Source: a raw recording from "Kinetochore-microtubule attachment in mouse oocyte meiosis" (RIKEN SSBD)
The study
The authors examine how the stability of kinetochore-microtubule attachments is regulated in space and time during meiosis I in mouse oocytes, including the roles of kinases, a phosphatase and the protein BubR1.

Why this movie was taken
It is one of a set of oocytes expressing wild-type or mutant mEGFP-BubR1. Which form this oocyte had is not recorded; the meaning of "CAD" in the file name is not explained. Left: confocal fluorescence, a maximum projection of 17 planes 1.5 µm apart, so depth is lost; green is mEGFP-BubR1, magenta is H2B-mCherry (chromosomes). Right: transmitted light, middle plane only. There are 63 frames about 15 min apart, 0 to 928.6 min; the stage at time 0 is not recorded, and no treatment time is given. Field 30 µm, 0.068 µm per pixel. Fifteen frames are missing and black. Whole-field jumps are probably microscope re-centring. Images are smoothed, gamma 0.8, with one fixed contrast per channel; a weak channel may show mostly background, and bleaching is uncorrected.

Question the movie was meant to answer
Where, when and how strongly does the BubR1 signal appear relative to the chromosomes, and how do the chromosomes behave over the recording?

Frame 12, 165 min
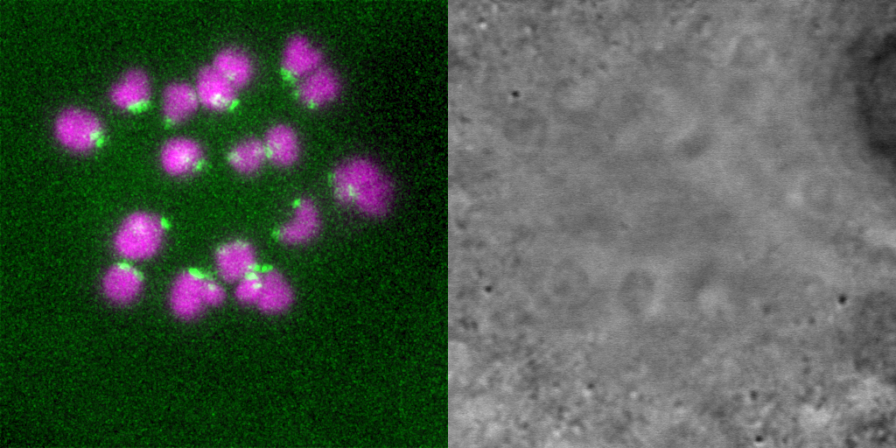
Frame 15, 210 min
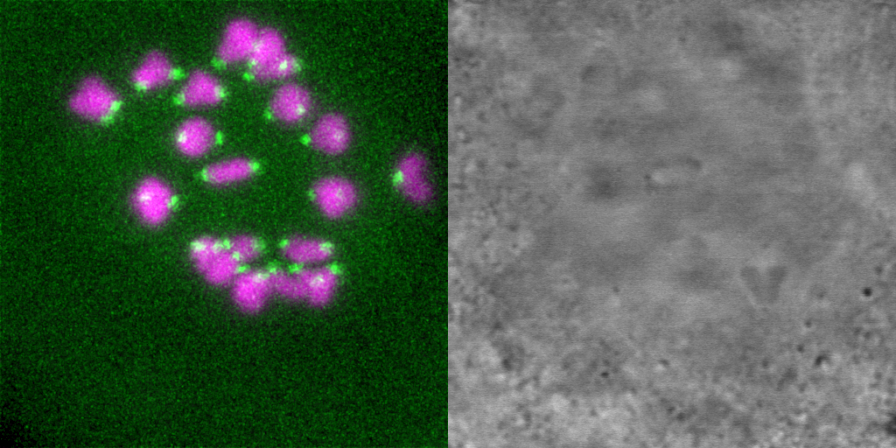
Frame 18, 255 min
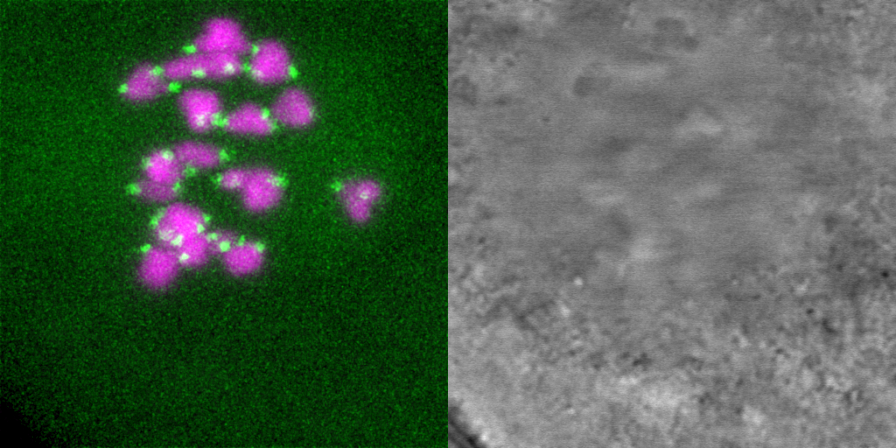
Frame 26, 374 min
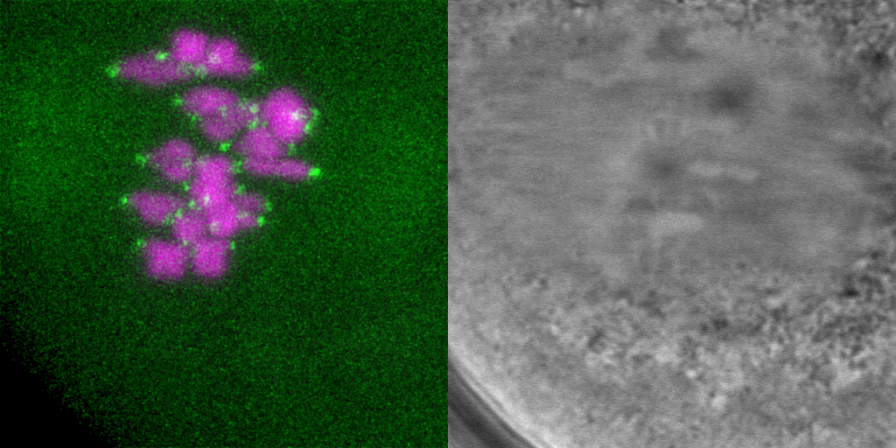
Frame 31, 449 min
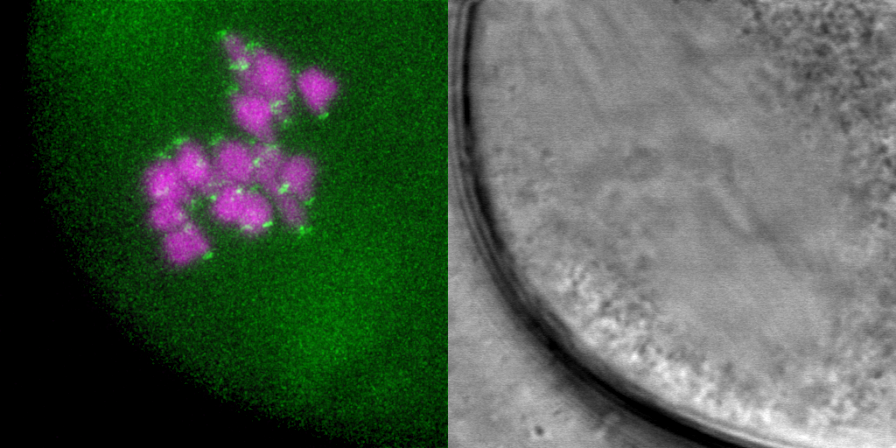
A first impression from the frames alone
A non-kinetochore BubR1 pool concentrates in the spindle region, turns with the spindle and reappears around the polar body chromosomes. Seen: beside the sharp foci, diffuse mEGFP-BubR1 forms two broad clouds on the poleward sides of the belt. They are clear by 285-315 min, strongest at 419-464 min, turn with the chromosome axis and fibrous cytoplasm after 419 min, and hold steady while kinetochore foci dim. A similar haze surrounds the polar body chromosomes at 599-644 min. Established: BubR1 can reportedly support attachment in mouse oocytes without sitting at kinetochores. Inference: the clouds could be a spindle- or pole-bound reservoir able to deliver phosphatase near attachments. Against this, organelle-poor spindle space may simply hold more of any soluble protein, and overexpression may exaggerate it.

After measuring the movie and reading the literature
Diffuse BubR1 is modestly enriched in the spindle
In a dividing mouse egg, some of the fluorescent chromosome-attachment protein BubR1 that is not on the chromosomes collects faintly throughout the granule-free spindle region and turns with it, perhaps mostly because organelles leave more room there for dissolved protein, a cause that remains untested.

First, what cannot be settled. There is no inert GFP, exchange measurement, microtubule drug or construct list here, so the cause of the haze is inferred. Nothing bears on phosphatase delivery.

Seen. Besides its kinetochore foci, mEGFP-BubR1 in this oocyte forms a weak haze filling the spindle region. It starts as a ball around the chromosomes and lengthens as the spindle becomes bipolar. Measured on an axis set by transmitted light alone, it exceeds off-spindle cytoplasm in 16 of 16 frames, median 1.52, an upper bound because the display hides an offset. It turns with the spindle: green and granule-free axes agree within 20 degrees in 15 of 16 frames. The visible area alone would give agreement in 11 of 16, so the convincing part is the turn itself, where green follows the spindle and not the area. Foci lose about a third of their intensity from frame 18 to 34 while the ratio does not fall. The first reader was right, except that the clouds peak at 494-539 min. The polar body haze declines away from the chromosomes in 4 of 4 frames, with help from cell shape.

Weaker. The two poles exceed the belt gaps by more than 5% in 11 of 16 frames, by 10-15%. My earlier figure of 18-25% used an axis chosen from the green signal and was inflated. In L10, the most similar movie, this happens in only 1 of 22 frames, although its spindle enrichment is the same (22 of 22, median 1.50). Projection of 17 planes, focus removal and chromosome displacement could produce a dip this small; they would not by themselves give the 1.5-fold enrichment.

Inferred. Worm oocyte spindles concentrate inert tetrameric GFP because organelles are kept out (PMC11222656), with 1.2- to 2-fold enrichments quoted for free tubulin. Passive partition of an overexpressed protein is the simplest account of L13 and L10, about 60%. A spindle- or pole-associated pool gets about 23%. What is new is only the protein, the species and the following of the turn.

Comparison. L17 and L23 carry a much stronger spindle label; L17 shows both poles brighter in 6 of 8 frames, smooth and sharply bounded. L23 has fibre-like texture and clumps beside the intact nucleus that organelle exclusion does not explain; its automatic axis failed, so it gives no count. They may carry another BubR1 form or a microtubule marker. The source text was unavailable. An inert mEGFP control and the construct list would decide.

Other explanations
1. Spindle- or pole-associated pool, or partition into the liquid-like spindle domain (PMC10899211): about 23% as main cause in L13. For: polar excess in 11 of 16 L13 frames and 6 of 8 L17 frames; strong L17/L23 label. Against: L10 1 of 22; excess only 10-15% once the axis is chosen without green; no fibres or clumps seen in L13/L10.
2. Transport from kinetochores to poles: about 8%. For: foci dim while clouds persist; Mad transport to poles is listed in PMC2765619. Against: ratio is already about 1.5 at frame 18 when foci are brightest.
3. Projection, chromosome displacement or focus-removal geometry: about 7% as sole cause of the whole haze, but it could well produce the 10-15% central dip. Against for the haze: 1.5-fold difference from off-spindle cytoplasm.
4. Autofluorescence or bleed-through: about 2%; green is at the clip level at frame 1 and rises gradually.
For L17/L23, a co-expressed microtubule marker, another BubR1 form, or a display stretch cannot be told apart.

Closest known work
Nearest: PMC11222656 (opened): in C. elegans oocytes tubulin, non-polymerising tubulin and inert tetrameric GFP concentrate in the nuclear/spindle volume, with organelle exclusion sufficient to explain it. Same: modest diffuse enrichment in an organelle-free spindle region. Left as new: the protein (mEGFP-BubR1), the mouse, and following it through a spindle turn.
PMC12214816 (opened): same group; mEGFP-BUBR1-WT and -3A overexpression in mouse oocytes. Spindle pool not discussed in passages read.
PMC10899211 (opened): describes the liquid-like spindle domain of mammalian oocytes; BubR1 not named in passages read.
PMC5770883 (opened): cites Touati et al. 2015 (not opened) that cytoplasmic BubR1 supports stable spindles in oocytes independently of kinetochores.
PMC2765619 (opened): overexpressed Bub3 in mouse oocytes is diffuse in the nucleus and around the breakdown area, then at kinetochores.

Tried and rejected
Axis chosen from green: gave 1.18-1.25 polar excess; replaced by the transmitted-light axis, which lowered it to 1.10-1.15. Transmitted-light axis in L23: failed, not used. Area mask as null for the turning test: it agrees in 11 of 16 frames, so only the turn is counted as evidence. Clouds as a sink for kinetochore BubR1: not supported, ratio flat as foci dim. Early frames 4-8: not usable because of a shadow. Absolute intensity between movies: not comparable. L10's green-axis belt-gap values at frames 35-45 rest on few or no pixels and were not used. Ten searches found no report of this BubR1 cloud.

